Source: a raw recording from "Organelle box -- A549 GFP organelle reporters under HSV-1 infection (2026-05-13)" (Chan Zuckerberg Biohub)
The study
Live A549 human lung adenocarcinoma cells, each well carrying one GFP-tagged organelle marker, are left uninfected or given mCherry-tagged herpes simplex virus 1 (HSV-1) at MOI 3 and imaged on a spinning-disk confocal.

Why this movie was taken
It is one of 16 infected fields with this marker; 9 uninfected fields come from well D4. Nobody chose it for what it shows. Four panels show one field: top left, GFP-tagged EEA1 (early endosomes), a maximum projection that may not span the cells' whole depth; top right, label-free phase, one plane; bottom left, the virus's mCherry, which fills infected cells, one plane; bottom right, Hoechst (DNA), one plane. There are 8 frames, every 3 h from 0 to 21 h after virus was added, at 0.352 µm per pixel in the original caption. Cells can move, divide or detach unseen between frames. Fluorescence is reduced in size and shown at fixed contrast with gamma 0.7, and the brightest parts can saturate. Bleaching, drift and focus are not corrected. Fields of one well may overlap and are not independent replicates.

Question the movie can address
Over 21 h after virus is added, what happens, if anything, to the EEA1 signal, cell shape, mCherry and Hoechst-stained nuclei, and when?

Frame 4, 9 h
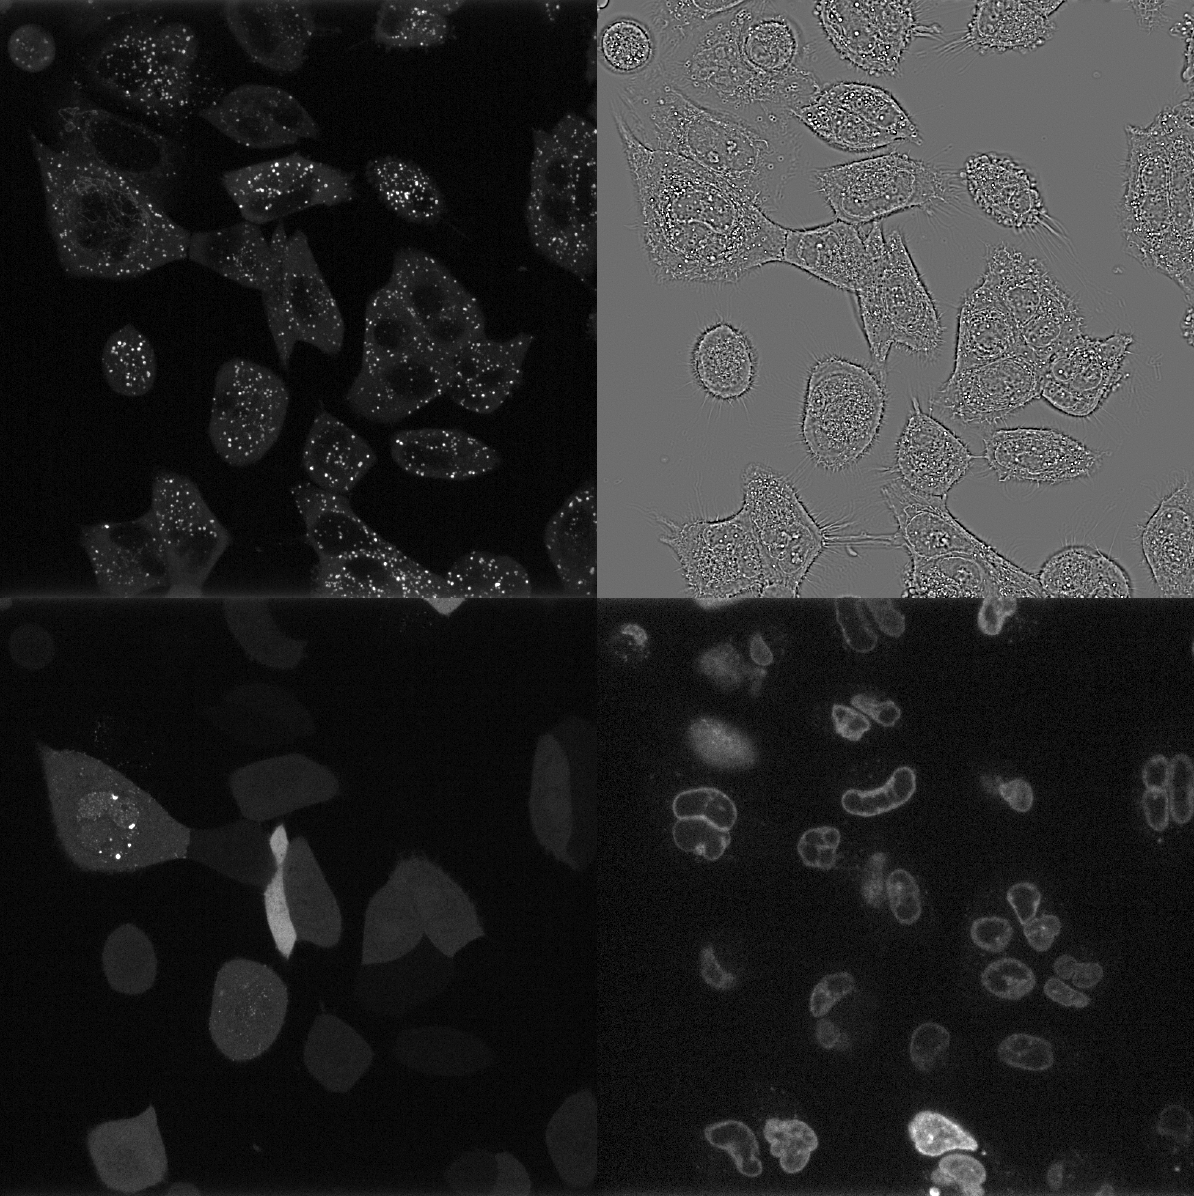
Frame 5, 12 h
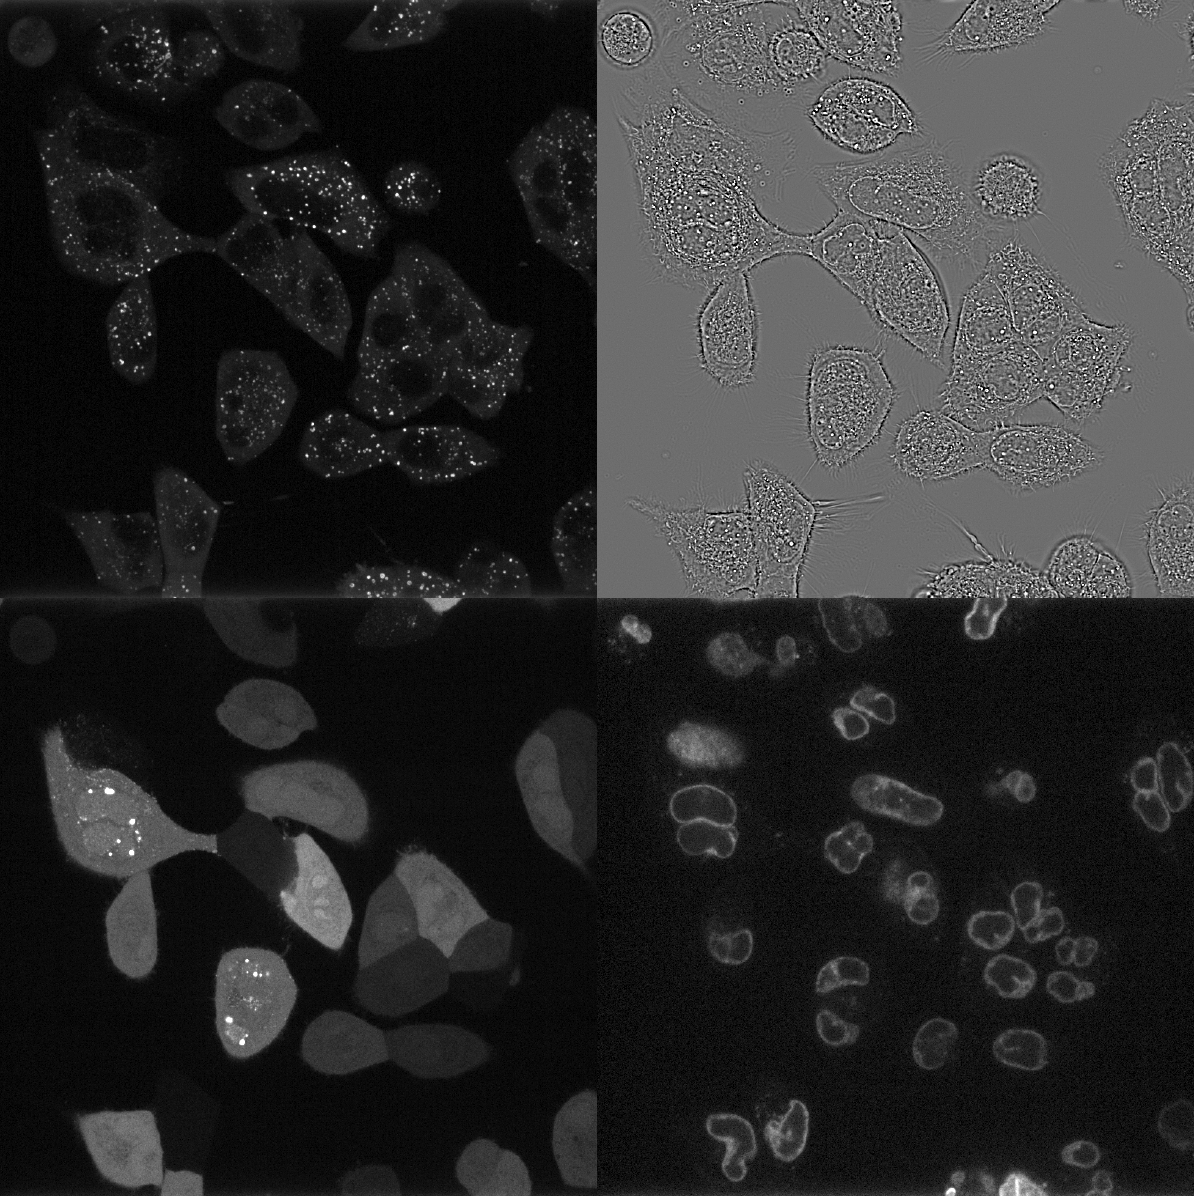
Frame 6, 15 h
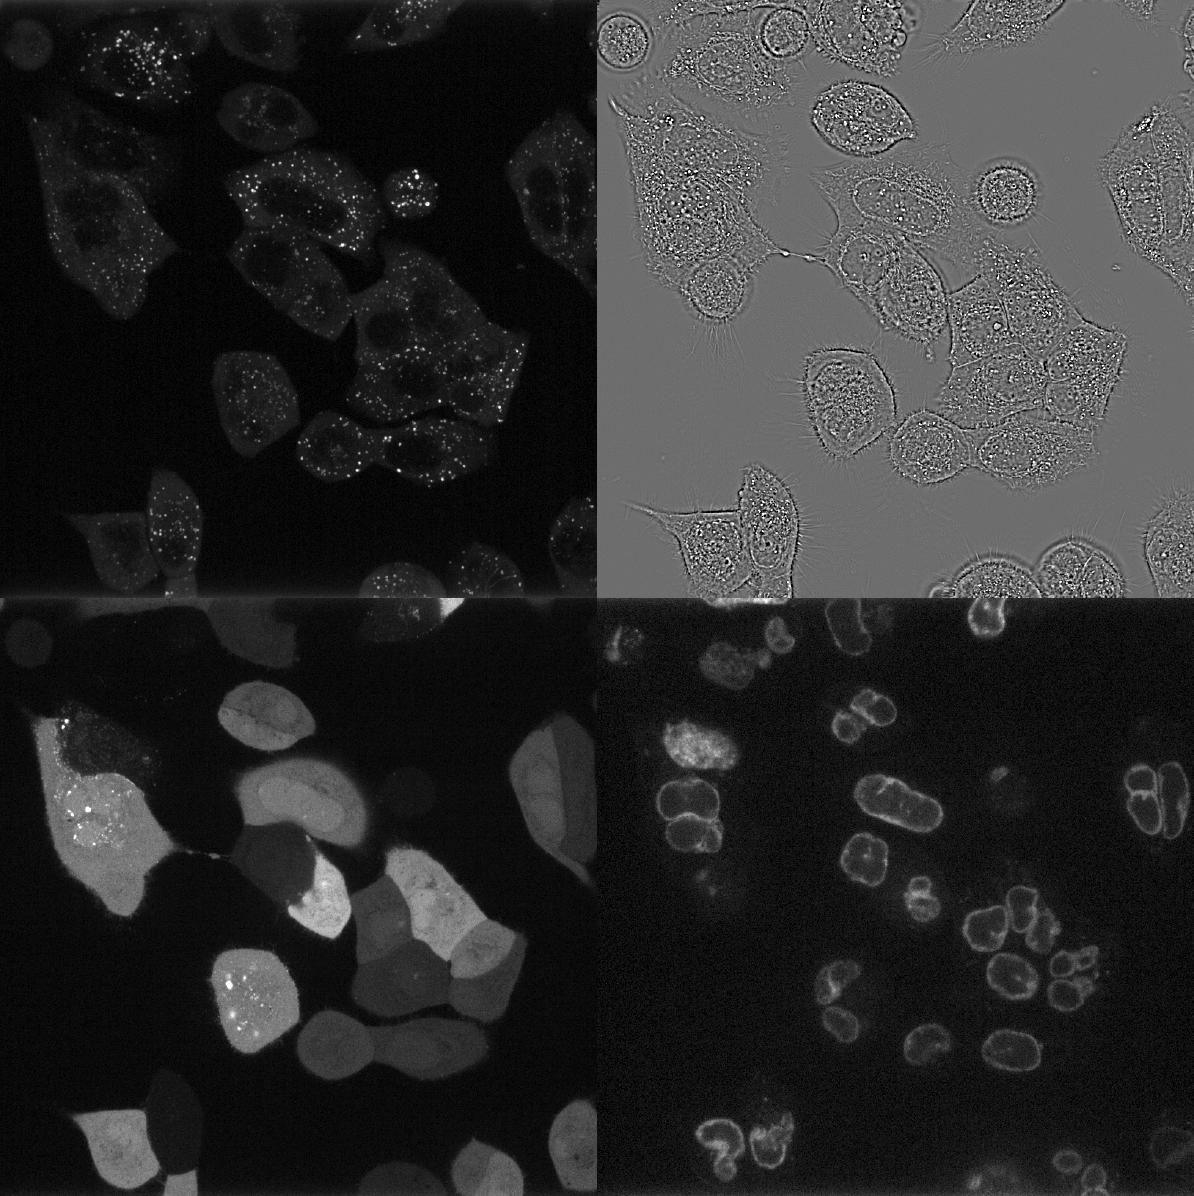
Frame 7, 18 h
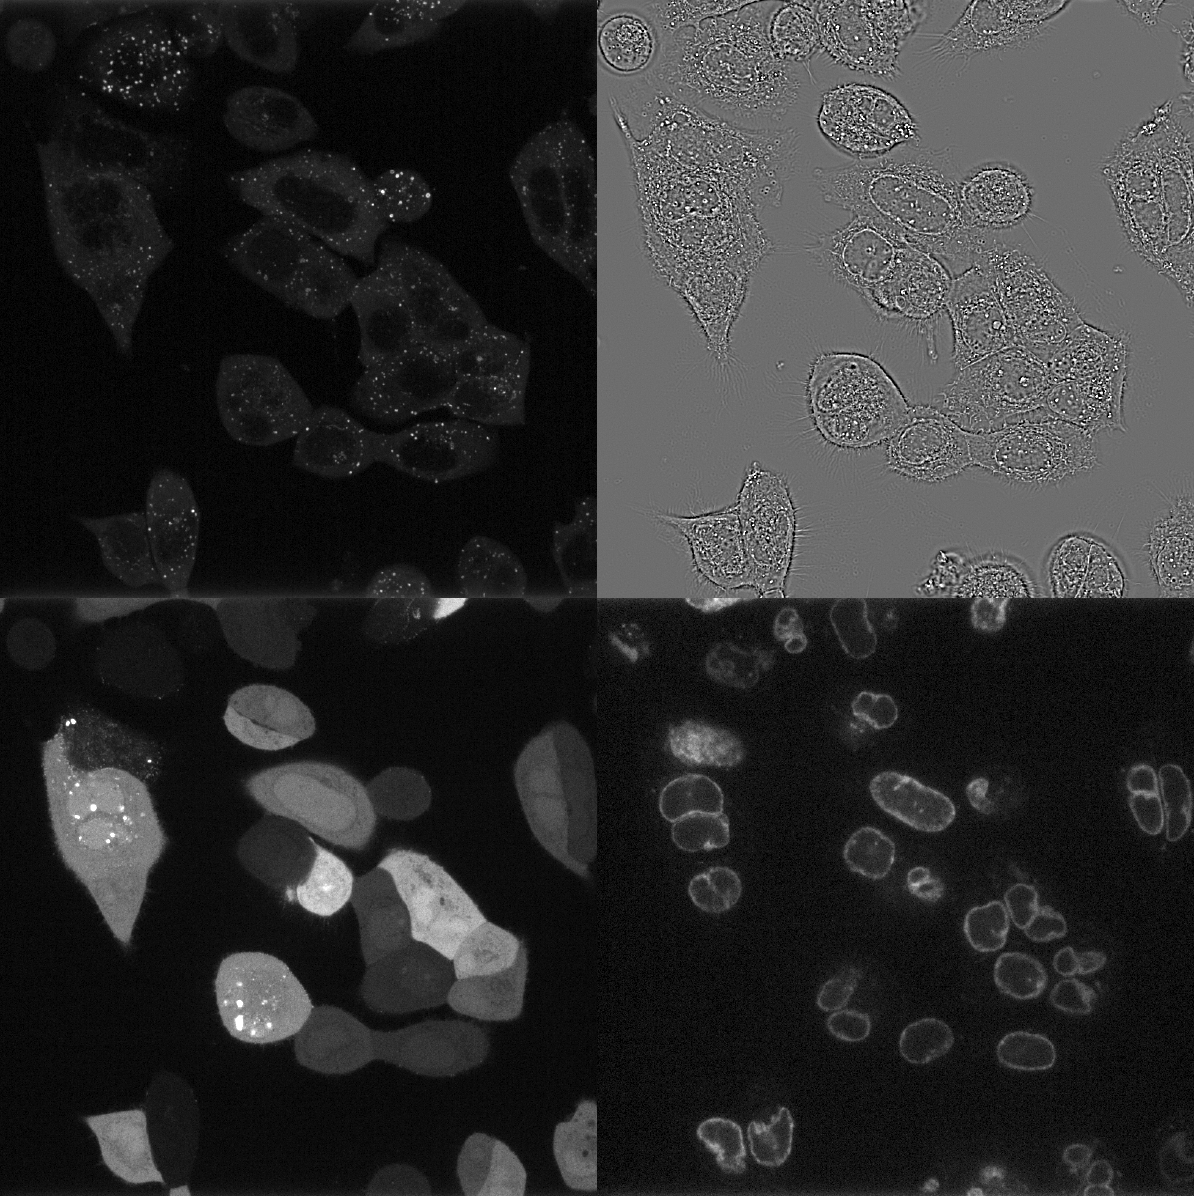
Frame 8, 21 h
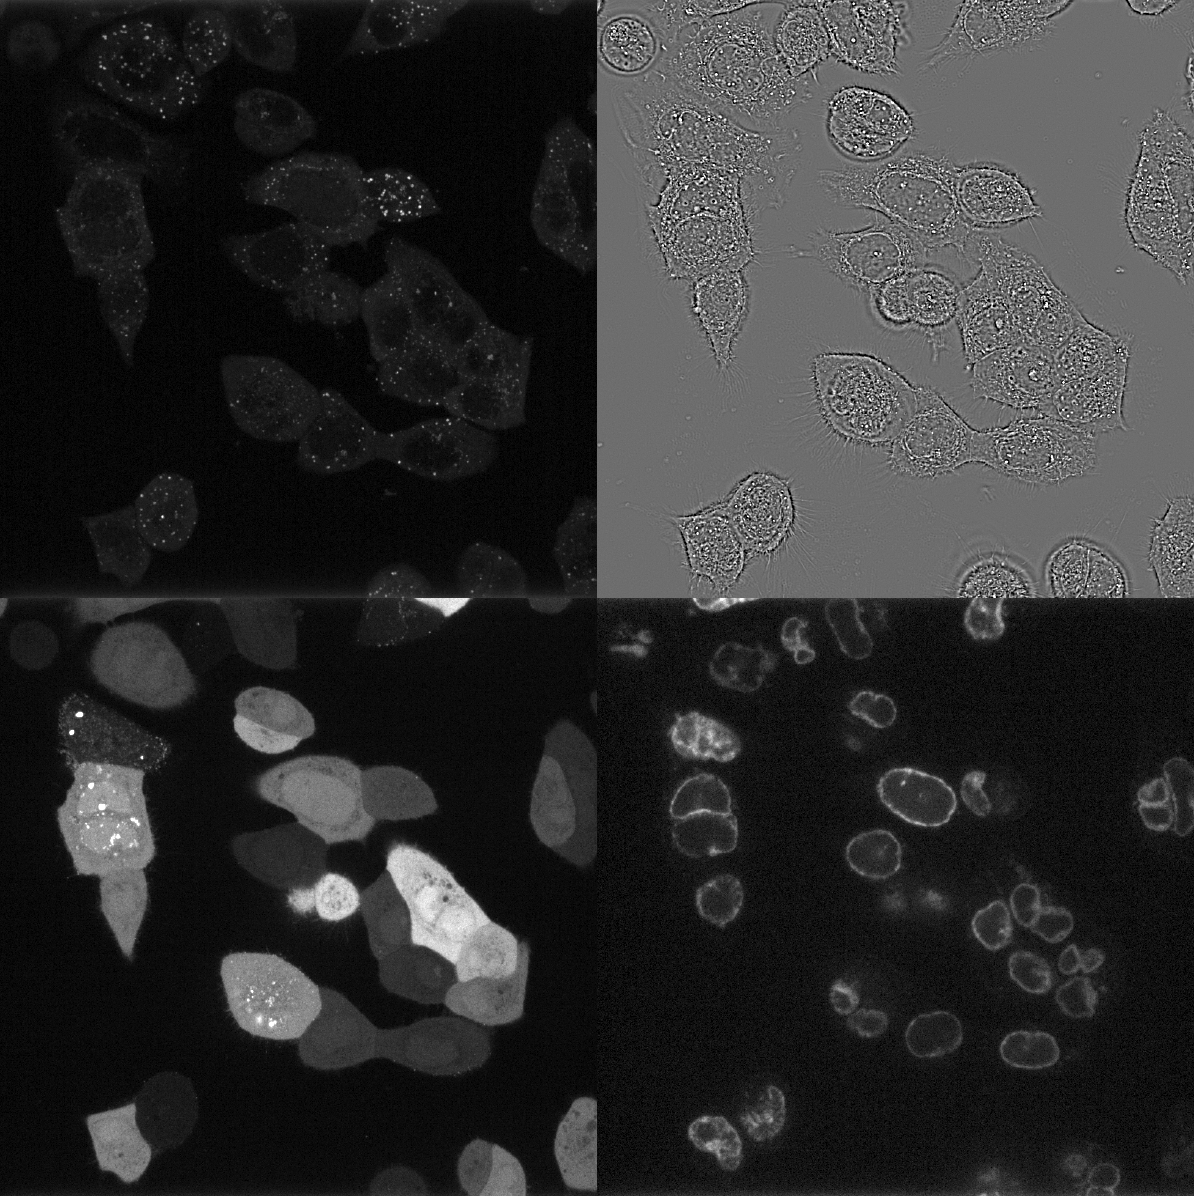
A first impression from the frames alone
EEA1 puncta disappear at a time set by each cell's infection stage, while diffuse EEA1 remains. Seen: bright puncta thin in the broad and oval cells from 9-12 h and fall about fivefold in the large cell between 15 and 18 h, whereas late starters retain bright puncta at 21 h. Cytosolic GFP remains visible and uninfected wells keep their puncta. Known: EEA1 needs PI3P and Rab5 on the membrane. Inference: recruitment may fail at a late stage of infection, rather than the whole protein being lost. Thickness, focus and an incomplete projection could exaggerate the drop.

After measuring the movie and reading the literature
Herpes-infected cells lose bright early-endosome spots
In one well of lung cells given herpes simplex virus, 54 of 64 tracked cells lost at least half of their bright EEA1 (early endosome) spot signal between 9 and 21 hours, against 1 of 35 uninfected cells, and the loss was only loosely earlier in cells whose viral reporter came on earlier.

First, what came out against the finding. The proposed timing rule is only partly right. Measured against each cell's own 6 h value, cells with earlier mCherry onset have lost more punctate EEA1 by 9 and 12 h (rho 0.27 and 0.36), but the link fades and is absent by 18-21 h; 5 of 10 late-onset cells halved before onset. The volume, second-marker and protein tests needed for the mechanism cannot be run on these movies.

The loss itself is firm within this well. EEA1 sits on early endosomes as bright spots over a cytosolic haze. Between 9 and 21 h, 54 of 64 tracked cells in four infected fields lost at least half of their punctate signal, against 1 of 35 in two uninfected fields. Spots become fewer, smaller and dimmer; small ones persist, so 'disappear' overstates it. The first reader's cells check out: the large cell drops 5.3-fold between 15 and 18 h, the oval and broad cells fall steadily, and the small round late starter keeps bright spots at 21 h.

Infection stage has some influence. In a single frame, later-onset cells hold more punctate EEA1 at each time from 9 to 21 h (rho 0.35-0.50), also after adjusting for area and diffuse GFP. At 18 h, 8 of 17 late cells but 2 of 47 earlier ones remain spot-rich. Same-frame differences argue against bleaching or whole-field focus as the main cause, and retraction is largely over by 6 h. A common clock with modest advancement by early viral expression fits best.

What the loss means is untested. Spots fall to 0.27 of their 9 h value while diffuse GFP falls to 0.73, against 0.81 in controls, so loss is preferential to spots. But diffuse GFP rises in only 4 of 64 cells and total visible GFP falls. The idea that recruitment fails while protein is spared is therefore not shown; a maximum projection would underweight released EEA1. Protein turnover under host shutoff, endosome consumption or conversion, and detachment all fit.

There is no source paper. The nearest paper opened, PMC7948757, reports that early endosomes, EEA1 included, gather beside the nucleus and later spread in staged HSV-1 infection. What is left as new is a live loss of EEA1 spots; ten searches found no report of it, though proteomic tables were not seen. The decisive experiment is full-volume imaging with a PI3P probe, Rab5 and a second marker, plus an EEA1 blot, in independent wells.

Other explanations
1. Common clock: all cells got virus at once and mCherry onset reports expression late or variably (about 0.3 as the whole timing story). For: half-fall before onset in 5 of 10 late cells, no fixed lag, onset link to fold change gone by 18-21 h. Against: same-frame correlations, and 6-12 h fold change.
2. Falling EEA1 protein through host shutoff plus turnover (about 0.3 for mechanism, may combine). For: total GFP falls, diffuse does not rise. Against: diffuse falls little more than in controls (0.73 vs 0.81) while puncta fall to 0.27; diffuse includes unmeasured autofluorescence.
3. Endosomes consumed, shrunk or converted (about 0.3). For: published clustering of early endosomes at envelopment sites. Against: no single juxtanuclear EEA1 mass in the views. No second marker to decide.
4. Rounding or thickness with incomplete projection (0.07 as main cause). For: cells retract by 6 h; spot width rises about 5.1 to 5.7-6.2. Against: retraction precedes most of the fall; the small round cell stays brightest; area adjustment does not remove the onset link.
5. Bleaching or focus (under 0.05 as main cause). Against: controls keep puncta; same-frame neighbours differ; largest drops are spread over intervals (15, 12, 17, 9 cells). Hoechst sharpness is a weak focus control: another plane, and chromatin itself marginates. The extra drops at 15-18 h may include some focus change.

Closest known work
NEAREST, PMC7948757 (opened): single cells infected with a timestamp HSV-1 and sorted into stages; Rab4a early endosomes gather beside the nucleus at stages 2-3 and respread at stage 4; EEA1 immunostaining is said to behave very similarly (its Fig. S3B, not viewable). Same: early endosomes change with infection stage in single cells. Left as new: loss of EEA1 puncta rather than redistribution, followed live to 21 h.
PMC5676043 (opened by keyword): live screen of 400 YFP-tagged host proteins over 12 h of HSV-1; reports nuclear SLTM and YTHDC1 redistribution; no EEA1 text hit.
PMC7539533 (opened by keyword): HSV-1 temporal proteomics; no EEA1 text hit, supplementary tables not seen, so total EEA1 is unchecked.
PMC8262985 (opened by keyword): recycling endocytic membranes needed for HSV-1 envelopment; no loss of EEA1 in the passages shown.
PMC8946653 (abstract only): VPS34 inhibition dissociates PI3P-binding modules from early endosomes; no virus.
PMC12162657 (abstract only): PI3P and Rab5 are needed to recruit EEA1.
PMC8469281 (abstract only): murine CMV reorganises early endosomes; different virus and phenotype.

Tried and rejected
Bleaching (controls stable), saturation (works against the drop), detection threshold (15 and 40 agree), area/thickness (partial correlations). The projection cannot be excluded as a contributor: GFP is a maximum projection of possibly incomplete depth, fields are reduced in size, and it could hide released cytosolic EEA1 or miss puncta in thick cells; it is unlikely to create the infected/uninfected contrast or same-frame differences.
Against my reading: the onset link to fold change is weak and gone by 18-21 h; 7/49 cells half-fall before onset; 10 of 64 infected cells did not lose half, and 12/17 late or never-positive cells did; the main movie shows no onset link at 9-12 h; baseline at 3 h correlates -0.41 with onset (p 0.02, n 31), opposite to the later link; 6 h baseline 0.06. Same-frame correlation with mCherry LEVEL is weak at 21 h (-0.20, p 0.05). mCherry-negative cells in the infected well match controls at 6, 9 and 15 h (p 0.17, 0.46, 0.51) but are lower at 12 h (12.7 vs 17.5, p 0.036, n 14).
Never-crossing cells were given onset 24 h and already-positive ones 5-7 h; dropping these leaves rho 0.30, 0.52, 0.44, 0.37, 0.28 (n 52). Lag medians (10.8, 8.4 h) include cells that never fell, set to 24 h. Automatic masks can merge neighbours, as with main_64, so mCherry-level masks were used for named cells. A check returned nothing and was rerun as 27 and 28.

